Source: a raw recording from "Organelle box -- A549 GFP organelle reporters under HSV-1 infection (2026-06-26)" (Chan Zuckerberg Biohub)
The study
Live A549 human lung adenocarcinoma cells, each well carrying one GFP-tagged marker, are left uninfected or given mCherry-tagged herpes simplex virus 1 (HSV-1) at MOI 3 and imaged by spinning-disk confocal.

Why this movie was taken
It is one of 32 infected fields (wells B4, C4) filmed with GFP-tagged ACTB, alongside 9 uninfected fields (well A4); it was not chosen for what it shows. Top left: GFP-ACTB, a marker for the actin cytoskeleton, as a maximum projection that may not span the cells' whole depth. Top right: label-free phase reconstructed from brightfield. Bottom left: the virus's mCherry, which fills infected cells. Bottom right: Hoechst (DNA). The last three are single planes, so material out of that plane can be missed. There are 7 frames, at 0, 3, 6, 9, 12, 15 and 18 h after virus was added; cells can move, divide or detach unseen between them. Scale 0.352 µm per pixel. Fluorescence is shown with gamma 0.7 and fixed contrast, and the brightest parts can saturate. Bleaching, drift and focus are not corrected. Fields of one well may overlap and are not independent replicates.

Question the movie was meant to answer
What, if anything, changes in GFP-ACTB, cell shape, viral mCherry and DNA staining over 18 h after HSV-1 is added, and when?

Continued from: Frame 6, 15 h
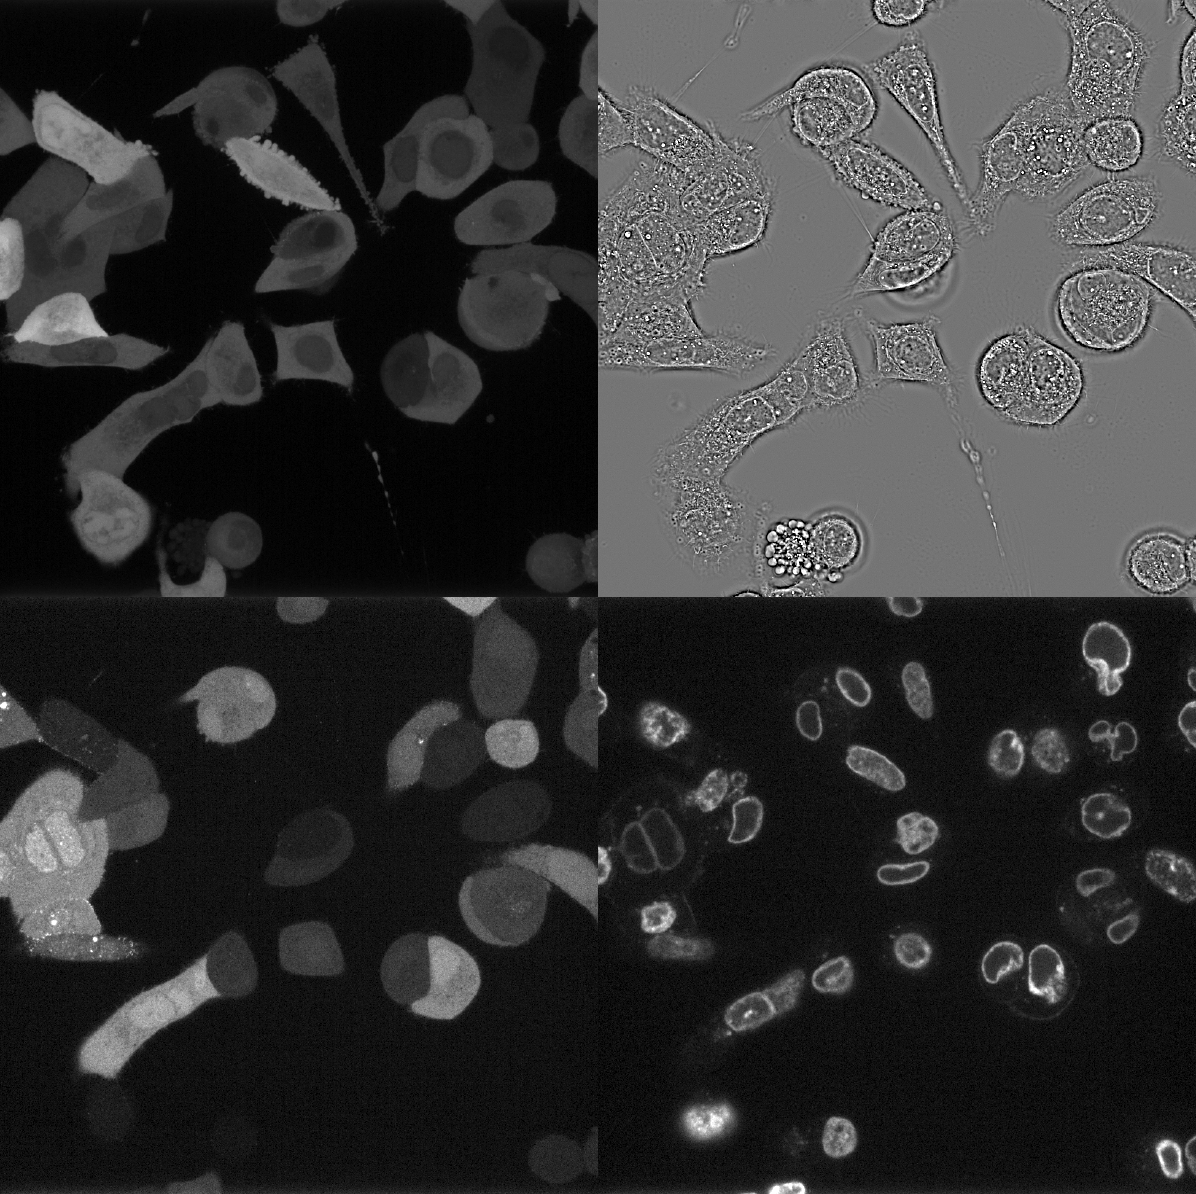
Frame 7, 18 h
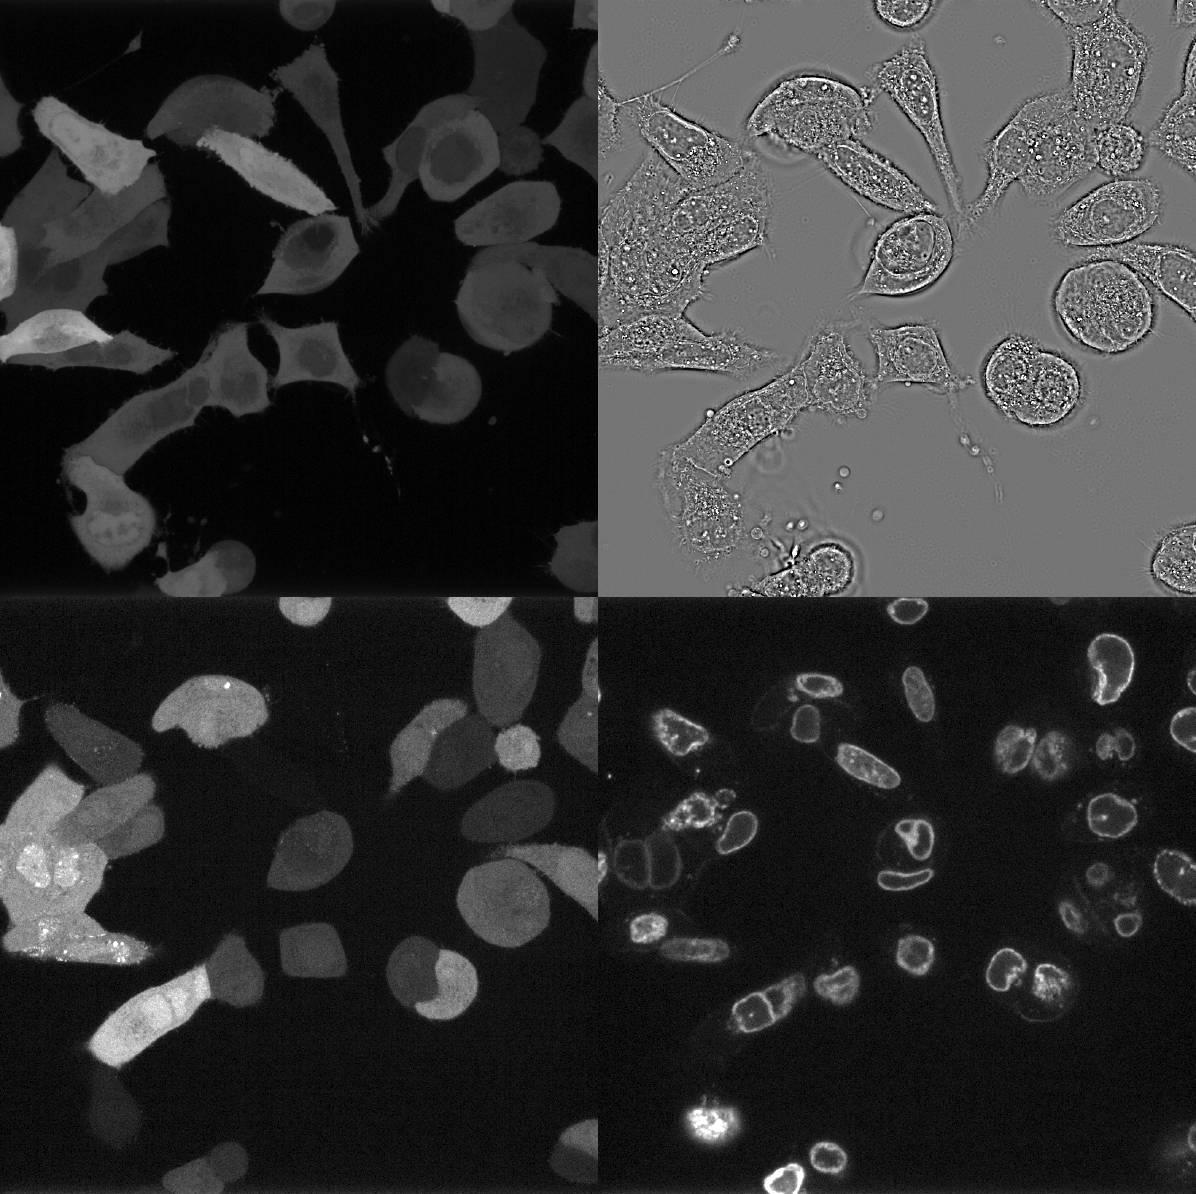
Some infected cells may now be merging, but even mCherry alone does not prove it. The large round mCherry-positive cell has lost the boundary between its crescent and dimmer centre: the centre has brightened to about the crescent's level. Mixing with continued synthesis could do this, but so could a later infection catching up. That second route is visible beside the binucleate cell, where two touching cells now match in mCherry while a sharp GFP-ACTB step still separates them. The central teardrop has only partly evened, with both parts brightening, and GFP-ACTB and phase still outline an inner body, so nesting or engulfment fits better there. The upper two-nucleus cell is the stronger fusion candidate: it has re-spread into one broad fan with nearly even mCherry and GFP-ACTB. Sharp steps persist in the rounded pair and beside the bright spindle, so fusion is not general.

Cortical behaviour still varies. The strong expresser has lost nearly all its blebs just as faint mCherry becomes detectable in it. The small mCherry-positive cell has shrunk and turned knobbly again, so its smoothing was temporary. The blebbed remnant has broken up into debris.

Infection is advanced in many cells, with rimmed nuclei and patchier mCherry in the binucleate cell's nuclei. Typical GFP-ACTB intensity is about a quarter below its 0 h level, against 2–15% in uninfected fields. Bleaching alone is therefore an unlikely cause; HSV-1 host shutoff, which degrades cellular mRNA [PMC7925104], is one possibility. The actin signal remains mostly diffuse without wholesale collapse.

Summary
Actin filaments and contractility normally keep these lung epithelial cells spread, while HSV-1 turns their nuclei into sites of viral transcription and DNA replication. At 0 h the cells formed a loose sheet. By 3 h some had rounded or narrowed, and a trace of mCherry appeared in a binucleate cell and its neighbour. By 6 h the sheet had broken into round and spindle cells with spikes and blebs, and mCherry was plain in several. It then brightened and spread unevenly until 18 h. From 6 h, many nuclei showed Hoechst pushed to a rim, as expected if replication compartments displace chromatin, and rims became commoner. Shape remained adjustable: the binucleate cell narrowed at 3 h and re-spread by 6 h, others re-spread from 12 h, and some blebs shrank. A few neighbours probably fused. One cell broke apart at 15 h, probably dying, and was debris by 18 h. GFP-ACTB stayed mostly diffuse, without visible wholesale collapse of actin, though fine filaments may have been missed.

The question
Largely yes, at 3 h resolution. mCherry is absent at 0 h, barely detectable in two cells at 3 h, plain in several at 6 h, and broader and brighter at 9–18 h. DNA rims are convincing from 6 h: nuclei brighter at the rim than the core rise from none at 0 h to about a third at 6 h and two-thirds at 18 h, against 0–7% in three uninfected fields throughout. Rounding begins by 3 h and is widespread at 6 h. Cell cover falls from 64 to 42% of this field by 6 h and then stays near 36–39%; uninfected cells imaged alike keep dividing and spread from 38–39 to 74–80% by 18 h. Two other infected fields also lose cover by 6 h, so the retraction goes with the infected wells, although virus addition and well effects remain possible. GFP-ACTB changes mainly with cell outline, spikes and blebs; it also dims by about a quarter, more than the 2–15% of uninfected fields. One field cannot give population rates, and the earliest rounding cannot be tied to infection cell by cell.

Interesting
1. Retraction began while mCherry was at most a trace, yet some infected cells later re-spread. Early viral signalling could loosen adhesion temporarily; imaging stress is unlikely, since uninfected cells kept spreading. The sequence is clear, its cause uncertain. Compare UV-inactivated virus and mock inoculum at short intervals, with a focal-adhesion marker.

2. A few neighbours seem to have fused: a round mCherry-positive cell and an mCherry-free cell became one two-nucleus spindle between 6 and 9 h, and an upper pair lost its mCherry step between 12 and 15 h. Another pair matched in mCherry while keeping a GFP-ACTB step, so even mCherry is not enough. Fusion is moderately likely in the first two; engulfment or stacking remains possible. Use three-dimensional imaging with a membrane dye, mix differently labelled cells, and infect with fusion-defective gB or gH virus.

3. In the binucleate cell, mCherry was even between nuclei and cytoplasm at 6 h, about 1.2 times higher in the nuclei at 9 h and 1.3–1.4 times at 12–15 h, then patchy by 18 h, while GFP-ACTB stayed low there. mCherry may be retained near replication compartments, though cell thickness could contribute. I am confident of the pattern, not the mechanism. Co-stain for ICP8, photobleach nuclear mCherry, and block viral DNA replication.

